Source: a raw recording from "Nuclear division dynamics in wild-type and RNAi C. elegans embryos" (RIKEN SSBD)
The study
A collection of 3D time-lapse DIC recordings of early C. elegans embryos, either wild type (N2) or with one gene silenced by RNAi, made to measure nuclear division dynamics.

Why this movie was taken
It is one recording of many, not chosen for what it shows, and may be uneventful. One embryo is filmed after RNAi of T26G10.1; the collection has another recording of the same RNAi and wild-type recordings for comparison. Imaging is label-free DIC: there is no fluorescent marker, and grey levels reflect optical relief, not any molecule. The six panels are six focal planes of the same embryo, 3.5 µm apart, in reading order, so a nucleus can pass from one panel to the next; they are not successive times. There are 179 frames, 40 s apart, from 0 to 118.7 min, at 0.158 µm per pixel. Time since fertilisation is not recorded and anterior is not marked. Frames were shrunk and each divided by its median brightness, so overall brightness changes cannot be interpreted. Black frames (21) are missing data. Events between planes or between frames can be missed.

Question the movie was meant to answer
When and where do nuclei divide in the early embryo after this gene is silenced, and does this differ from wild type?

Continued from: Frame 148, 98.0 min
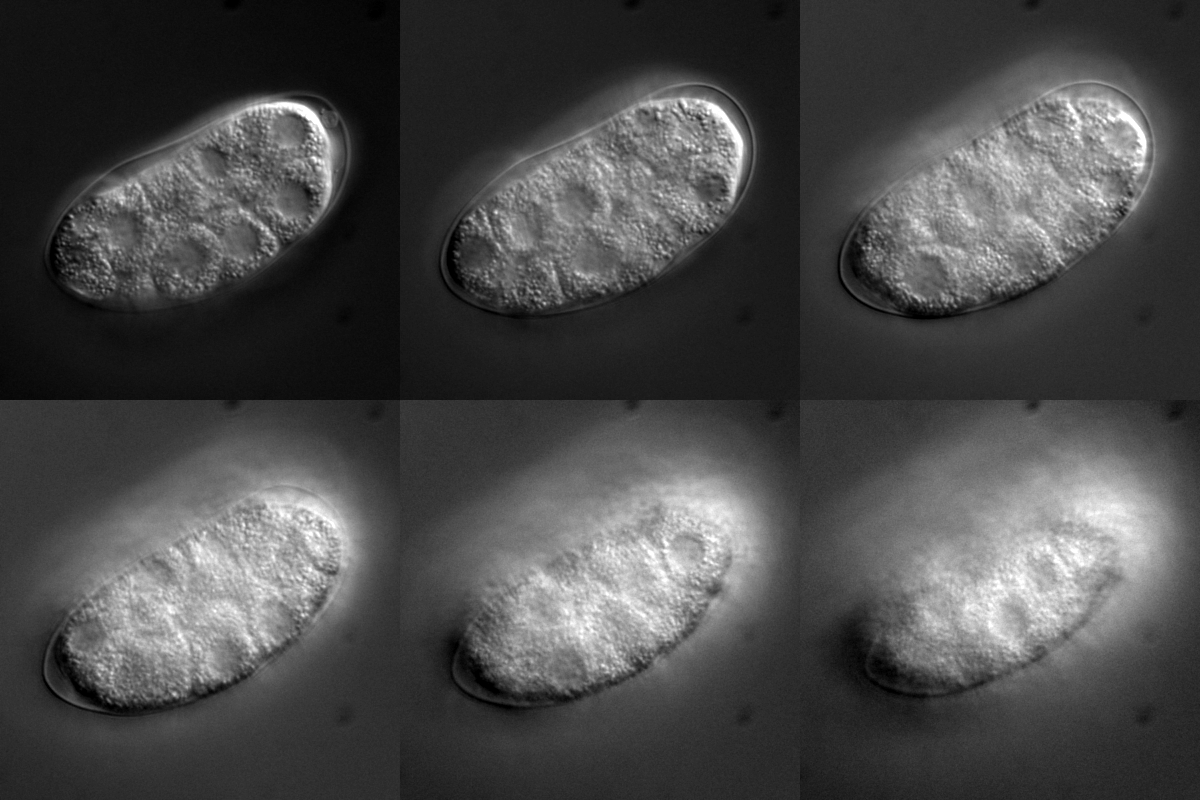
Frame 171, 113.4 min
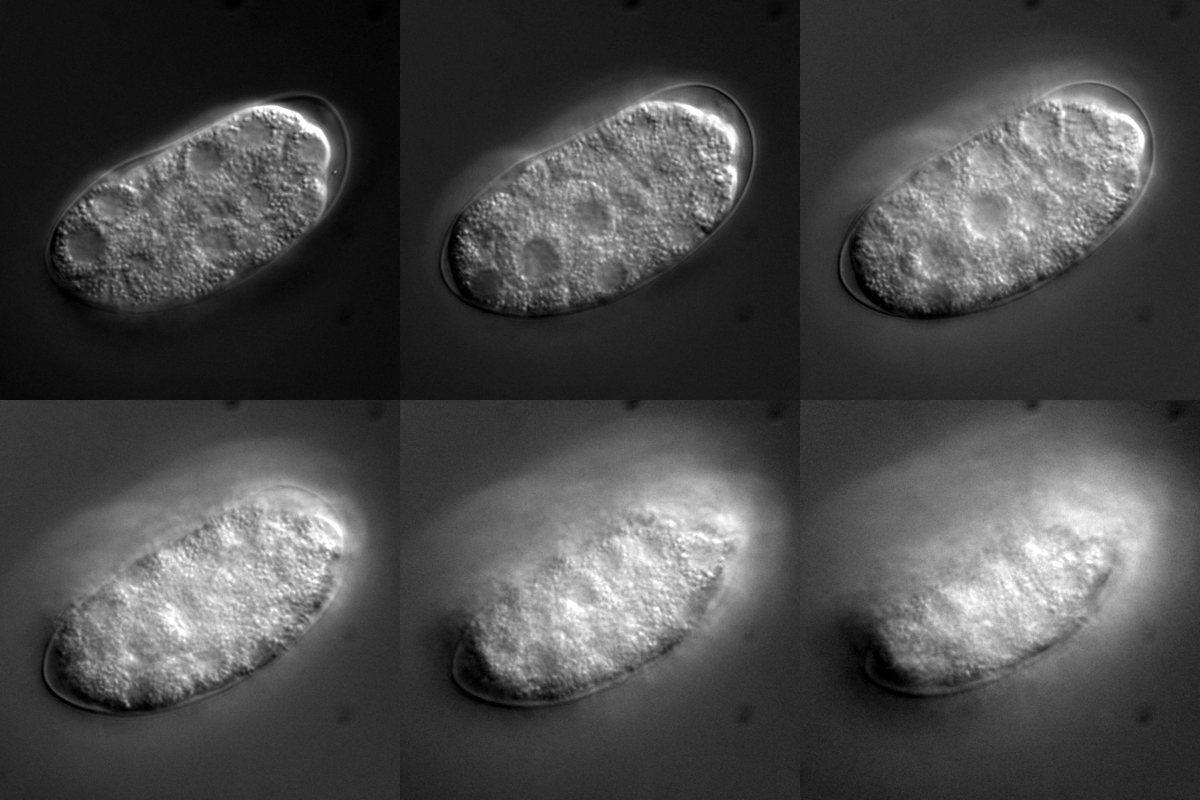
Most AB cells probably pass through their next nearly synchronous mitosis, while Ea and Ep complete their move into the interior and stay in interphase. Anterior shallow nuclei swell and are crisp through 105.4 min, presumably by nuclear import. By 108.0 min they are lost and clefts cut the anterior surface; smaller, rounded nuclei appear by 113.4 min, consistent with daughters. This comes roughly 26 min after the last AB round, and such lengthening AB cycles are normal.

The probable C daughters divide first. One, on the posterior flank, and the other, deeper, lose their nuclei at about 101 min, and notches with small rounded cells appear along that flank by 102.0–103.4 min.

Ea and Ep keep large, round nuclei. Ep's has gone from the shallowest plane to the second by 102.0 min, and Ea's now lies between the second and third, about 5 µm deeper than at its birth. This strengthens the case for ingression, although apical constriction is not resolved. Their long cycle gives them time to move inside before dividing.

The posterior tip keeps a round nucleus throughout, with a second close by from 103.4 min; the persistent one could be P4, which cycles slowly in wild type. RNAi shows no evident arrest.

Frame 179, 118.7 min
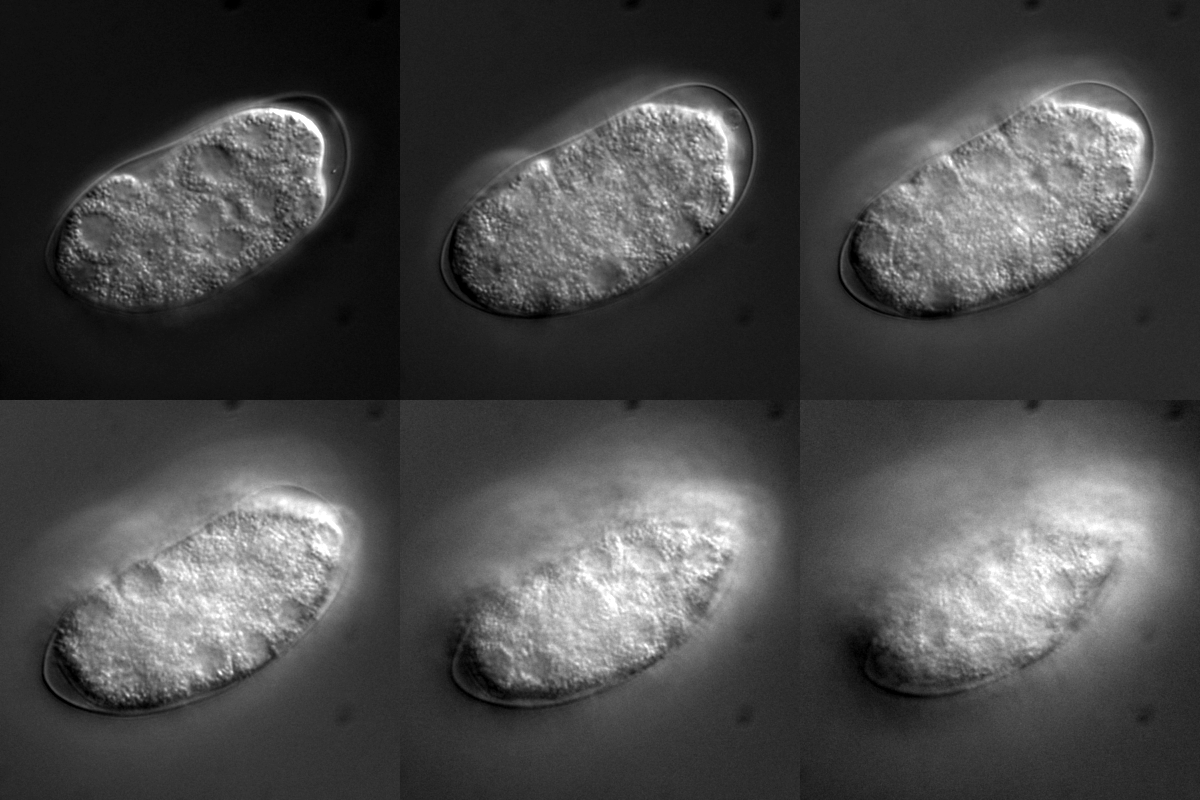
The two internal cells are now probably entering mitosis together, ending their long interphase. Their large nuclei, one central and one posterior, are crisp at 114.0 min, soften from 115.4 min and are lost by 118.0 min, leaving granular cytoplasm in the second and third planes. Near-simultaneous loss favours envelope breakdown over drift, although no spindle or furrow is visible. It also strengthens their identification as the sisters Ea and Ep, which were born at about 72 min and so have spent roughly 45 min in this cycle, against about 20 min for their mother. In wild type that extension lets them move inside before dividing to make four gut precursors. Both had left the shallowest plane before this, so the order of ingression and then mitosis appears normal; whether neighbours had fully covered them is not resolved.

Several shallow nuclei, including one near the posterior tip, stay round, so this mitosis is not embryo-wide. A cleft deepens on the posterior flank from 115.4 min, probably a neighbouring cell rounding or dividing, and a straight new-looking boundary appears near the tip by 117.4–118.0 min.

The recording ends with nuclei still cycling in a lineage-dependent order. T26G10.1 RNAi shows no evident arrest or reordering here; knockdown strength is unknown.

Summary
The zygote turns sperm-derived polarity into unequal daughters, and each lineage then runs its own cell-cycle clock. Ruffling and a deep pseudocleavage furrow came first. Pronuclei met posteriorly at 10.0 min, then centred and rotated by 13.3 min, presumably drawn by dynein and microtubules. A posteriorly displaced division, complete-looking by 19.3–20.0 min, made a larger AB and smaller P1. AB divided obliquely through depth by 32.7–34.0 min, and P1 followed, closing by 36.0 min. The AB daughters divided near 46–48 min, EMS near 52–53 min and P2 by about 55 min. Later AB rounds came at about 63–67, 80–88 and 105–113 min. MS divided near 70 min, E by 72.7 min, C near 76 min and P3 probably near 84 min; the C daughters probably divided near 101–103 min. Ea and Ep moved inward from about 88 min and lost their nuclei together by 118.0 min. Nuclei swelled in interphase, vanished at presumed envelope breakdown and re-formed smaller in daughters, while clefts deepened and relaxed. Motors and polarity proteins were inferred, not seen.

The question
The movie answers this largely for the early divisions. Timing and place are clear through four cells: unequal AB/P1 (21.3 min), then AB before P1 (32.7–36.0 min). ABa's furrow (46.7 min), EMS's (52.0–53.3 min) and E's (72.7 min) are also visible, and P2's daughters appear by 55.3 min. ABp, MS and C divisions rest on nuclei and boundaries; P3 and later lineages are less certain. No arrest or reordering appears after T26G10.1 RNAi. P1 follows AB by about 2.6 min, within the roughly 1.3–3.3 min of the wild-type recordings. Successive AB rounds, timed by the burst of cell movement at each division, are about 14.6, 16, 19 and 27 min apart, against about 14, 15, 17 and 25–26 min in three wild-type embryos. The second recording of this RNAi is slower still, at about 16–17, 18 and 22 min for the first three. Division order thus looks unchanged and cycles perhaps slightly longer, but temperature is unrecorded, the samples are few and knockdown is unverified, so the slowing cannot be assigned to the gene. Maternal ribosomes or protein could also mask an effect.

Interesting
1. AB intervals lengthen step by step, from about 14.6 min to 16, 19 and finally 27 min, and the wild-type embryos slow in the same pattern. Cycle duration is known to rise as cell volume falls in this embryo (PMC4309120), so shrinking cells or their maternal supplies could explain it. I am confident of the trend; the few-percent excess over wild type is tentative. Histone–GFP lineage tracing in temperature-matched RNAi and control embryos would test it.

2. The probable Ea and Ep stayed in one cycle for about 45 min, moved 3.5–5 µm inward between about 88 and 102 min, and only then lost their nuclei, by 118.0 min. This fits an extended gut cycle that allows ingression before division. The inward shift is measured; identity is likely from their origin in E, and mitotic entry is moderately likely. An end-1 reporter with membrane and histone markers would test identity and closure of the surface.

3. Pseudocleavage constricted the zygote deeply at 6.0 min, yet relaxed almost completely by 10.0 min. Cortical contractility may have been strong, or merely within normal variation. The furrow and its reversal are certain; any RNAi link is speculative, because the wild-type recordings viewed begin too late to show this stage. Furrow depth and NMY-2–GFP flow could be measured in replicate RNAi and control embryos.

